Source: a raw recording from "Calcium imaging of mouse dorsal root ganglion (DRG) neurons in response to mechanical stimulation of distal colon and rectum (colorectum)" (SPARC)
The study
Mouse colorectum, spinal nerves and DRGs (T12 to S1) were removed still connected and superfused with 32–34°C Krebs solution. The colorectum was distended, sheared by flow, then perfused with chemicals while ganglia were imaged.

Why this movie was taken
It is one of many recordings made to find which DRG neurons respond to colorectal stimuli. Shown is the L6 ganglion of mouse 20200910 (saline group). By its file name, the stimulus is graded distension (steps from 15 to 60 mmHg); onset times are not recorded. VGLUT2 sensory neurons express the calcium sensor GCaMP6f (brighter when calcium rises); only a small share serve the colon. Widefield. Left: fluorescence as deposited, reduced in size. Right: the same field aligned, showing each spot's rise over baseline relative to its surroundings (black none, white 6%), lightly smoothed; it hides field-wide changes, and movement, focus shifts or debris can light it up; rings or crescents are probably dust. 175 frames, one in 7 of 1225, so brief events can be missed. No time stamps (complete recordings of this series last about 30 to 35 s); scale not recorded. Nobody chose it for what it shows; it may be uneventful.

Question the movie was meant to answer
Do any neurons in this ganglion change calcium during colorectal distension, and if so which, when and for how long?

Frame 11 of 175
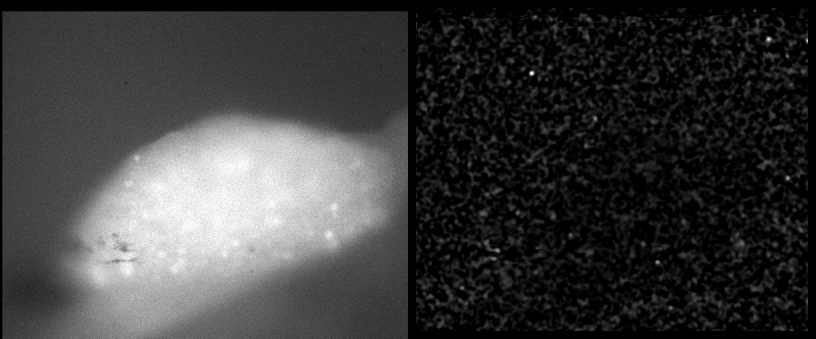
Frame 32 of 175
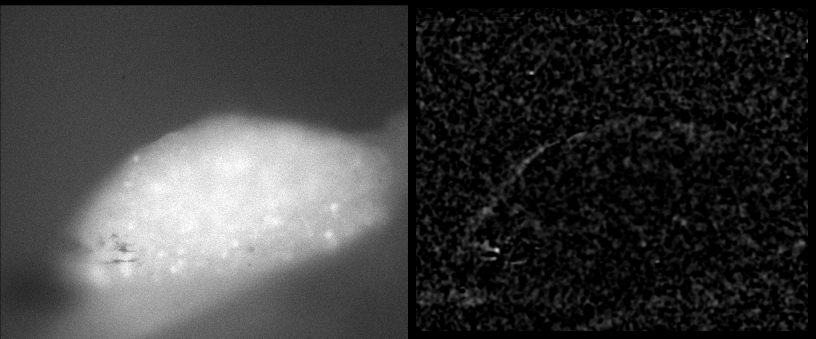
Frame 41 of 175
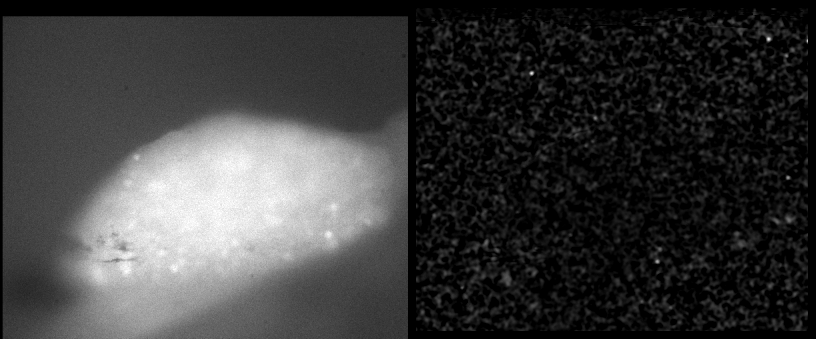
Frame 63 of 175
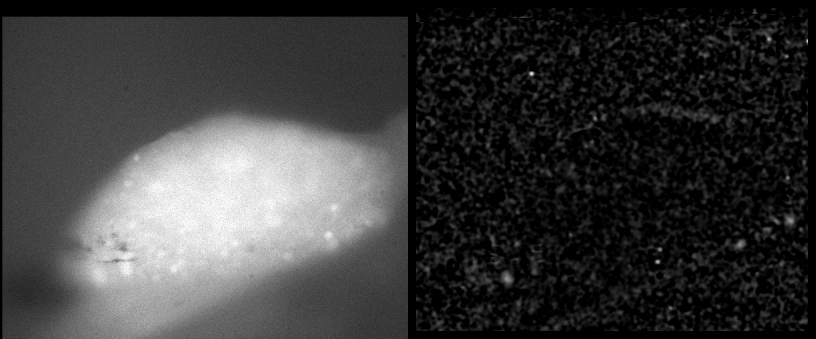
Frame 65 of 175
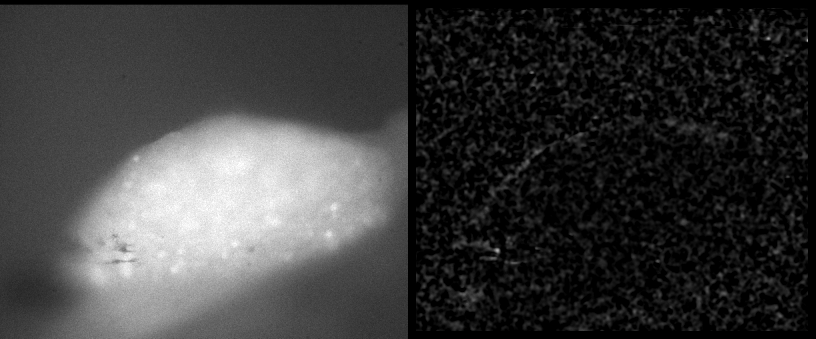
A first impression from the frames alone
One afferent soma bursts repeatedly, inside, between and after the probable distension steps. Seen: a compact, cell-sized spot rises in a few frames and fades over about 1–3 s at a fixed place in the tissue. Peaks are near frames 12, 51, 69, 88, 122, 143 and 158, with a rise at frame 175, while margin and debris signals stay nearly level around most of these peaks. The events at 69, 143, 158 and 175 fall outside the displacements. Established: spikes invading a soma give this fast rise and slower decay with GCaMP6f. Inference: this is real neuronal firing, and the neuron does not need the pull to fire. It is the only cell here whose activity separates cleanly from tissue motion. Its organ of origin is unknown.

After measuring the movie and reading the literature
One sensory neuron fires irregularly, not step-locked
In a mouse sensory ganglion still wired to the bowel, one nerve cell gave brief calcium flashes about once every four seconds both during and between the presumed bowel stretches, and a cell at the same spot did so at unrelated times in one of two other recordings of that ganglion.

What cannot be tested comes first: there is no pressure log, unstimulated control or nerve block, so the cell's target organ and the cause of its firing stay unknown.

The first reader's cell is real. A small bright soma near the left end of this L6 ganglion brightens and fades nine times, starting near frames 11, 49, 68, 87, 121, 136, 141, 157 and 174. All nine difference images peak at the soma. None of 300 random sites had even five such rises, and a whole-ganglion search returned this cell alone, with nothing in the inverted movie. The events are not a product of the processed right panel or of my alignment: they remain in the left panel without my registration, while the ring changes by at most 0.33%. Size reduction and the 8-bit ceiling would shrink them; keeping one frame in seven can hide or merge brief events but cannot create a local rise lasting several frames. The strongest, at 143 and 157, occur in still tissue.

Does the pull drive it? Four growing displacement holds presumably mark the pressure steps. In this movie 4 of 9 events fall inside holds and 5 outside. In Lyr3, another focus of the same ganglion, a soma at the same registered position, again the only one detected, gives eight clear events at other times, 6 inside holds. Pooled, 10 of 17 fall in holds that fill 58% of the time (p 0.60); including one release-edge rise from each run makes it 12 of 19 (p 0.41). Event times do not coincide between runs beyond chance. Firing locked to the steps is therefore unlikely. Modest modulation is not excluded: Lyr3 alone leans towards holds and the main movie away from them. Lyr1 gives no detection, only a blurred hint, so the repeat is 1 of 2 recordings of this ganglion. That Lyr2 and Lyr3 show one cell, not two at different depths, is inferred from position.

If holds are the published 5-s steps, a frame is about 0.2 s and the cell fires about every four seconds, with decay like the group's single-spike transients. 'Bursts' overstates most events; one to a few spikes each is simpler.

The source text read reports evoked responses only. The nearest paper, PMC11017743, already shows unprovoked transients in about 10% of L4 neurons of control mice in vivo. What is left as new is one L6 cell in a bowel-attached preparation. Injury discharge after dissection is an equal alternative; acute nerve section raises spontaneous activity within minutes in rats. The practical value is a caution against calling distension responders from a single run.

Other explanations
1. Movement, focus or debris (about 2% for the whole set). Against: 143 and 157 occur with the field still; the ring and marks do not follow; random sites do not do it. For: the rises at 130 and Lyr3 129 sit on release edges and were dropped in both runs.
2. Distension-evoked or modulated firing (15–20%). For: 7 of 9 Lyr3 events lie in holds counting 129, 6 of 8 without it; the mean Lyr3 signal is higher in holds (0.87 against 0.01%); event 68 follows the second release, and the largest cluster begins 6 frames after the last. Against: pooled 10 of 17 is chance; the main movie has the opposite bias; 6 of 17 events after the last release is not significant (p 0.19). With 17 events, modest modulation is not excluded.
3. Two different cells stacked in depth in Lyr2 and Lyr3 (10–15%). For: different focus; absence of a clear signal in Lyr1. Against: near-identical position, sole active site in each. The 5 of 9 in the main movie stands alone.
4. Injury discharge from dissection rather than resting firing: untestable, as plausible.
5. Afferent of another organ, or a flow- or contraction-driven colonic afferent: untestable; colorectal cells are under 10% of L6.

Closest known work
Nearest: PMC11017743 (opened): spontaneous calcium transients in L4 DRG in vivo, blocked by lidocaine on the nerve; about 10% of neurons in control mice, 32% after CFA. Same: unprovoked transients in DRG somata, including uninflamed animals. Differs: GCaMP6s, in vivo, L4, no bowel attached. Left as new: one L6 example in the colorectum-attached ex vivo preparation, with a repeat at the same site under the distension protocol.
PMC6513768 (opened in passages): same group, ex vivo L6; spike-validated GCaMP6f transients (over 3%, baseline in 1–2 s); evoked responses only in the passages read.
PMC7991386 (opened): evoked responses, single-spike duration 1.31 s.
PMC3791392 (opened): colonic afferent endings silent in slack colon, firing during maintained stretch; different site and dye. It argues against simple resting firing if the cell is colonic.
PMC12140901 (opened): clustered firing after nerve injury, never in sham; here a single cell, no injury model.
PMC6529466 (opened): rapid spontaneous L4 activity after acute L5 section in rat; relevant to the injury rival.

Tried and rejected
A first detector, with a broad movement exclusion and per-pixel noise, missed even this visible cell and was discarded; the revised one finds it, but was tuned after that failure, so the 300-site control is the more independent test. The first draft dropped the release-edge event in one run but kept it in the other; both treatments are now given and agree. OFF response: 2 of 17 events within 8 frames of a release, not above chance. Lyr1 as a simultaneous second plane: the 136–147 cluster is absent there, so probably a separate run. 'More active outside holds' in the main movie reverses in Lyr3 and is not claimed.

